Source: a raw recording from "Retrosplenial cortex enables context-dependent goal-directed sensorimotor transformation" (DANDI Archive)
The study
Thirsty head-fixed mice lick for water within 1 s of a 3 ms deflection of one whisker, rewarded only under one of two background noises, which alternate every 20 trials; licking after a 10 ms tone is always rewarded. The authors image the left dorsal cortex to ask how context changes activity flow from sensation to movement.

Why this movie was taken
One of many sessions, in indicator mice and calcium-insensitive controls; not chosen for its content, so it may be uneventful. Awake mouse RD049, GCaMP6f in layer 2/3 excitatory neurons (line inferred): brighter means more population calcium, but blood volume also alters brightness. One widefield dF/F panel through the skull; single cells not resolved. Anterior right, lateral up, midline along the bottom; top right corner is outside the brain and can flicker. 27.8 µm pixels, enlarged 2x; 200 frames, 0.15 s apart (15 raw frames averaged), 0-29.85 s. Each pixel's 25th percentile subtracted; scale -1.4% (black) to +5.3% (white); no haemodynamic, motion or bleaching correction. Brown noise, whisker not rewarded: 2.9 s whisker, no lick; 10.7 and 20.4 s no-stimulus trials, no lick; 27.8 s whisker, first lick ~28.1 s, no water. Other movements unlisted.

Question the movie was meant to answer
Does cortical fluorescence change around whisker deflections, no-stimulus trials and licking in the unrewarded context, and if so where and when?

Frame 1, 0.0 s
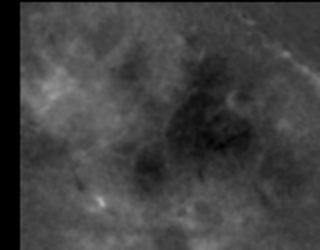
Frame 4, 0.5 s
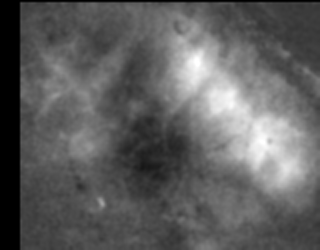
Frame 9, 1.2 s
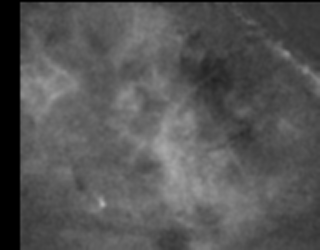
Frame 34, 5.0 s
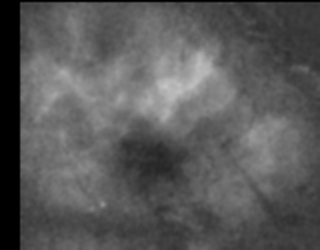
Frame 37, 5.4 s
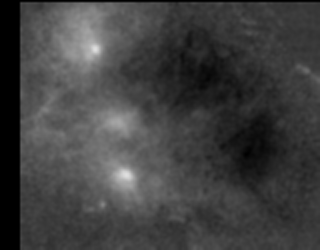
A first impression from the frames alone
Orofacial and frontal cortex plunge as whisker cortex responds to the first deflection, and a milder decline follows the second although the mouse licks. Seen: a modest tongue-jaw and frontal bout is present before each deflection (2.4-2.85 s; from 27.3 s). After the first, both areas fall to the bottom of the scale by 3.15 s and stay low until about 3.75 s. After the second they decline at 27.9 s and are at or below baseline at the 28.1 s lick. The first trough has the same two-lobed layout as the 0.75 s bout. Known: orofacial suppression after whisker responses is described in a related task (PMC8285666), stronger when a no-lick response is correct. Inference: the deflection may reset or suppress ongoing mouth-motor activity. Because a decline also preceded a lick, suppression of this layer 2/3 signal would not by itself block licking. Spontaneous bouts also end this way (1.05 s, 19.5 s), so coincidence is possible.

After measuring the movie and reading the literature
Mouth-area cortex dips after one whisker flick
After one of two whisker flicks in this clip, one the mouse rightly ignored, mouth and frontal cortex dimmed abruptly as whisker cortex lit up, but an equally large drop happened without any flick and none of seven whisker trials in five other movies (one from a calcium-insensitive mouse) showed it, so cause is untested.

Cause is untested: this is one correct rejection, with no face video or haemodynamic correction, and no other correct-rejection whisker trial among the movies available.

A thirsty mouse heard the noise in which a whisker flick earns nothing. It ignored one flick and wrongly licked to the other. The first reader noticed that mouth and frontal cortex went dark as whisker cortex answered the ignored flick.

The pixels bear this out in 1 of 2 deflections. Averaged tongue-jaw and anterolateral motor signal fell from 1.69% to -1.17% within 0.3 s while both whisker areas rose by 1.7-1.9%, starting in the same frame; it stayed low for five frames and recovered at 3.9 s. The dark region has the shape of the bright bout at 0.75 s (r = -0.89). The trough is partly clipped, and zero is only each pixel's 25th percentile, so going below zero does not show suppression below rest. The second deflection was followed by a weak decline that a fifth of level-matched moments equal.

Timing favours a link: the fall opens the lowest 0.75 s window of the clip, and shuffled stimulus times land that close in 4% of shifts, before allowing for selection by eye. But the largest falls, at 1.05-1.2 s, had no stimulus, the same map (r = 0.91) and a whisker-cortex rise. Of 14 other whisker-cortex rises in this clip, one was followed by as deep a fall. The animal makes this switch spontaneously.

None of seven whisker trials in five other movies repeats it; none was a correct rejection, so this is weak evidence either way. Blood remains possible in part: the GFP mouse's fastest fall equals those of the other GCaMP movies. What GFP lacks is the opposite sign in whisker and mouth areas.

The kind of event is known. The same laboratory showed that whisker deflection transiently suppresses tongue-jaw cortex in expert mice, in calcium and spikes, helping to withhold licking (PMC8285666), in both regular- and fast-spiking units (PMC9187120). There the whisker-evoked dip belonged to hit trials; the stronger correct-rejection effect followed an auditory cue. The source paper's captions say tjS1 and ALM averages are plotted for correct trials in this context, though the text read mentions no dip; silencing tjS1 raised licking there, so low tjS1 is not a simple brake.

I judge the observation sound and its cause undecided: about 45% triggered by the flick, 40% chance end of a bout, 15% blood or motion. The claim that suppression of this signal does not block licking is not supported, because the second decline is ordinary.

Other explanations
(1) Chance end of a spontaneous bout, about 40%. For: a larger unstimulated fall at 1.05-1.2 s with nearly the same map and a simultaneous whisker-cortex rise; level-matched 5.3%. Against: circular shift 4%, post hoc; no fall at the two no-stimulus times, although their starting level was lower (0.72 and 0.78 against 1.22).
(2) Stimulus-triggered stop of jaw or tongue movement, with cortex following: contained in the leading 45% and inseparable without face video.
(3) Blood-volume or motion contribution, about 15%. For: no correction; trough correlates -0.32 with a vessel pattern, though -0.27 without a trough. Speed does not exclude it as firmly as I first wrote: the GFP movie's fastest 0.3 s fall (1.57%) matches those of the four other GCaMP movies (1.28-1.66%), and scaled to its own sd (2.24) it is close to this movie (2.59). Against: opposite signs in neighbouring areas, two-lobed layout, recovery in one frame, largest absolute fall of the six movies. One GFP movie is a weak control.
(4) Processing: averaging 15 raw frames (0.15 s) hides the order of events and blurs onset; subtracting each pixel's 25th percentile sets an arbitrary zero, so below zero does not mean suppression below rest; the display floor clips depth; there is no projection. None of these can create a 2.9% step restricted to these areas. The 30 s excerpt, chosen before the finding was picked by eye, limits it to one event.

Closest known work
Nearest: PMC8285666 (opened): same lab, wide-field calcium plus spikes; whisker deflection transiently reduces tjS1/tjM1 activity in hit trials of expert mice, more than in early-lick trials; tjM1 manipulation changes early licking. Same: stimulus, tongue-jaw areas, sign, relation to withholding. Differs: delayed-lick task, trial averages, calcium dip measured at 160-210 ms, response diminished in misses. The first reader's citation needs a correction: stronger suppression in correct rejections than misses was there after the auditory cue, not after the whisker.
PMC9187120 (opened): whisker deflection rapidly decreases RS and FS firing in tjM1 of expert mice across superficial and deep layers.
PMC13346651 (opened at matched passages): context-gated whisker task; no tjM1 recording in the passages read.
PMC6859494 (abstract only): tjM1 encodes licking direction.
Left as new, if causal: only the single-trial, longer form in a no-delay context task, during an ongoing bout; one event.

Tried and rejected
Second deflection, level-matched: ordinary (21%). No-stimulus times 10.7 and 20.4 s: no fall (-0.14, -0.42), but starting levels match poorly. RD051 miss: a faint dark tjS1 patch at 20.7-21.0 s, but tjS1 was lower at 20.1 s and the change is ordinary. Vessel-pattern test: not decisive. Speed against the GFP movie: rejected as an argument against blood. General opposition of whisker and mouth cortex: rejected; changes correlate +0.14 here and positively in all five others. Whisker-cortex rises above 1%: of 30 in the other five movies, none was followed by an orofacial fall beyond 1.4%. Needed but not runnable here: many correct rejections matched for starting level, face video, haemodynamic correction, unclipped raw values.

